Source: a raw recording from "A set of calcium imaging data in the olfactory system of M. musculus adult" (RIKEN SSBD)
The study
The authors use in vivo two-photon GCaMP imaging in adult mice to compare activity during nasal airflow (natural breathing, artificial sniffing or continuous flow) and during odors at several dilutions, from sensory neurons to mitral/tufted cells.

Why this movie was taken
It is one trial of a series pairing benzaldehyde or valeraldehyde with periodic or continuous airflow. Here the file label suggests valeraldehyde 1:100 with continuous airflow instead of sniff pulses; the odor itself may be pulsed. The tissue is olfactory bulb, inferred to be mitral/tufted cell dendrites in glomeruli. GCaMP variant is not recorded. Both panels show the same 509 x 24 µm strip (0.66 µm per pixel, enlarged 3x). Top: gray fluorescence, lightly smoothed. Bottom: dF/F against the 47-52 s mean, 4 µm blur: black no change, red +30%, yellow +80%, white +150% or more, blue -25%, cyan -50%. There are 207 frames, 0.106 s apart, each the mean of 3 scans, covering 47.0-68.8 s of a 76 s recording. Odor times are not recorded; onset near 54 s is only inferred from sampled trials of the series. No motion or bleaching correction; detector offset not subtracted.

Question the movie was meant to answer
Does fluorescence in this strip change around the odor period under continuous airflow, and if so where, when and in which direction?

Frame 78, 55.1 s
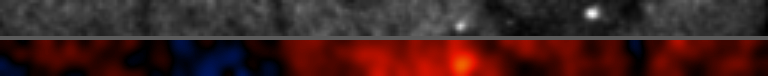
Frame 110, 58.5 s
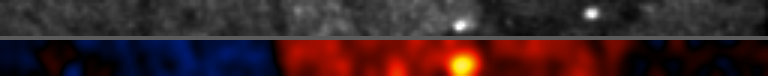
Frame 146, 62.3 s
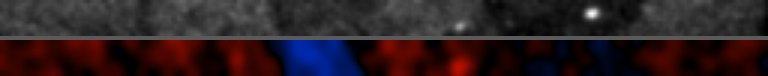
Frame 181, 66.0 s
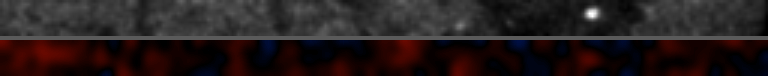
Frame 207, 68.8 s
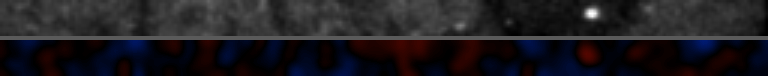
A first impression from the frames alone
The narrower glomerulus turns from excitation to suppression while the pulses continue, then drops far below rest. Its noted peaks fall from about 60% to 10-15%, while the larger tuft's later peaks decline only slowly. It is below reference at the larger tuft's peaks (57.6, 58.7, 59.4, 60.0 s), then 20-25% below across its full width at 60.7-61.3 s. Sensory adaptation alone could shrink the peaks but would not readily explain calcium below rest. Inference: growing inhibition or hyperpolarization removes tonic calcium. A sharp border and opposite changes next door argue against bleaching or general movement.

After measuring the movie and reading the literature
A glomerulus drops below rest after odor pulses
One small glomerulus in a mouse's olfactory bulb responded less and less to repeated odor pulses and then sank well below its resting level for several seconds once they stopped, while its brighter neighbour did not.

The strong claim does not hold: with valeraldehyde, the narrower glomerulus does not clearly turn to net suppression while pulses continue (0 of 2 trials). What holds is a marked decline of its responses and a drop below rest afterwards, seen in 6 of 6 movies of this strip.

In the main movie odor pulses came about every 0.6 s. The larger tuft fell from +308% at the first pulse to +216 and then +164%. The narrower glomerulus fell from +127% to about +20%. Its apparent opposition to the neighbour is largely timing, as it peaks about 0.17 s later. Its later troughs reach -25%, but two other glomeruli also have sub-rest troughs, and every pulse still lifts it above rest. Averaged over a pulse cycle it ends near zero here and near +10% in the replicate.

After the last pulse it falls 43% below rest on the gray scale, about 19% on the color scale, which keeps a detector offset. It recovers with a time constant near 3 s. The drop fills the glomerulus and stops at its borders, while three glomeruli rise 20-28% and the larger tuft sits at +4%. Lateral drift is about 0.1 um, no pixel is clipped, and frame averaging cannot create a change lasting seconds. Axial movement was not measured but fits the sharp borders poorly.

The drop repeats: -36% in the other valeraldehyde trial, about -60% in two benzaldehyde trials under continuous airflow, about -70% in two with periodic airflow, where reversal during the pulses is clear. It is not unique to this glomerulus: with benzaldehyde two others drop too. It is absent in the larger tuft after valeraldehyde (2 of 2), although that tuft was excited more, and excitation did not predict undershoot over 24 region-trials.

The mechanism is untested. The reader held that sensory adaptation would not take calcium below rest. That is weak: if resting output depends on tonic input, losing the input lowers calcium. Published dual imaging favours reduced drive; another study inferred bulbar inhibition. Against reduced drive here, resting fluctuations did not fall after valeraldehyde in the main movie, and benzaldehyde gave a deeper drop with less adaptation.

Adapting, biphasic and polarity-switching glomeruli are already in print; PMC8474650 is the nearest opened. This is a repeatable further case from one strip. The probable source paper could not be read and may already plot it.

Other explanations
1. Growing inhibition between or within glomeruli (the first reader's reading), about 35%. For: L1, L2 and R are suppressed 32-39% at the first pulse; PMC8474650 saw polarity switches in M/T output but none in input; benzaldehyde deepens the drop without collapse of the pulses. Against: in valeraldehyde trials N is lowest after B is back near rest, so inhibition must outlast visible drive; L1 and L2 rebound upward. A mixture with reduced drive is quite possible. 
2. Cell-intrinsic after-hyperpolarization, about 10%. For: with benzaldehyde the strongly excited N, B and R all undershoot. Against: B after valeraldehyde is excited more and does not (2 of 2); over 24 region-trials excitation and post-pulse level are unrelated (rho -0.11, p 0.59; regions pooled, not independent). 
3. Axial movement, general dimming or bleaching, about 3%. Against: confined to N in the valeraldehyde trials, seam unchanged, neighbours level or up, repeats, recovers. Not directly excluded without a z control. 
4. Indicator, averaging or display effect, about 2%. Offset alters the percentage, not the sign; both panels agree; no clipping. Three-scan averaging (0.106 s) can blunt peaks and troughs of 0.6 s pulses but cannot make a drop lasting seconds. The narrow 24 um strip samples one plane and a slice of each glomerulus.

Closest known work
Nearest, opened in passages: PMC8474650. Same: two-photon imaging of M/T glomerular dendrites; 18/500 measurements rise to the first odor presentation and are suppressed by later ones, not seen in input. Differs: separate odor presentations; no seconds-long drop after a fast pulse train in the passages read. 
PMC8059884, opened in passages. Same: adapting and biphasic (excited and suppressed) responses, 26/748 glomerulus-odor pairs; M/T suppression matched by glutamate suppression, with OSN adaptation, receptor inhibition or external tufted cells as candidates. Differs: glutamate sensor, sniffing preparations; suppression window ends 500 ms after odor. 
PMC7335155, opened in passages: inhibitory OSN responses exist; no adapting-then-undershoot result there. 
PMC4585128, abstract only: habituation after 30 s odor with reduced peripheral input. 
PMC6474342 (Economo et al.) could not be opened. 
Left as new: only this case, a post-train drop with a recovery time near 3 s under continuous airflow, set against a neighbour that lacks it.

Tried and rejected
Net reversal within the valeraldehyde train: 0.6 s running means give about zero in 117 and +10% in 116; not supported. 
Sub-rest troughs as special to N: rejected, L1 and R have them too. 
Post-odor drop as special to N: rejected across odors, B and R also drop with benzaldehyde. 
Movement: only sub-pixel lateral drift; z not testable. Bleaching: rejected by recovery. Black clipping: none in N. 
Undershoot as payback for excitation size: no relation over 24 region-trials. 
Loss of fluctuations as a sign of lost tonic firing: mixed; the rescaled version ran in a check but its output was cut off, so it is not used. 
Exponential recovery fits failed in all four benzaldehyde trials.

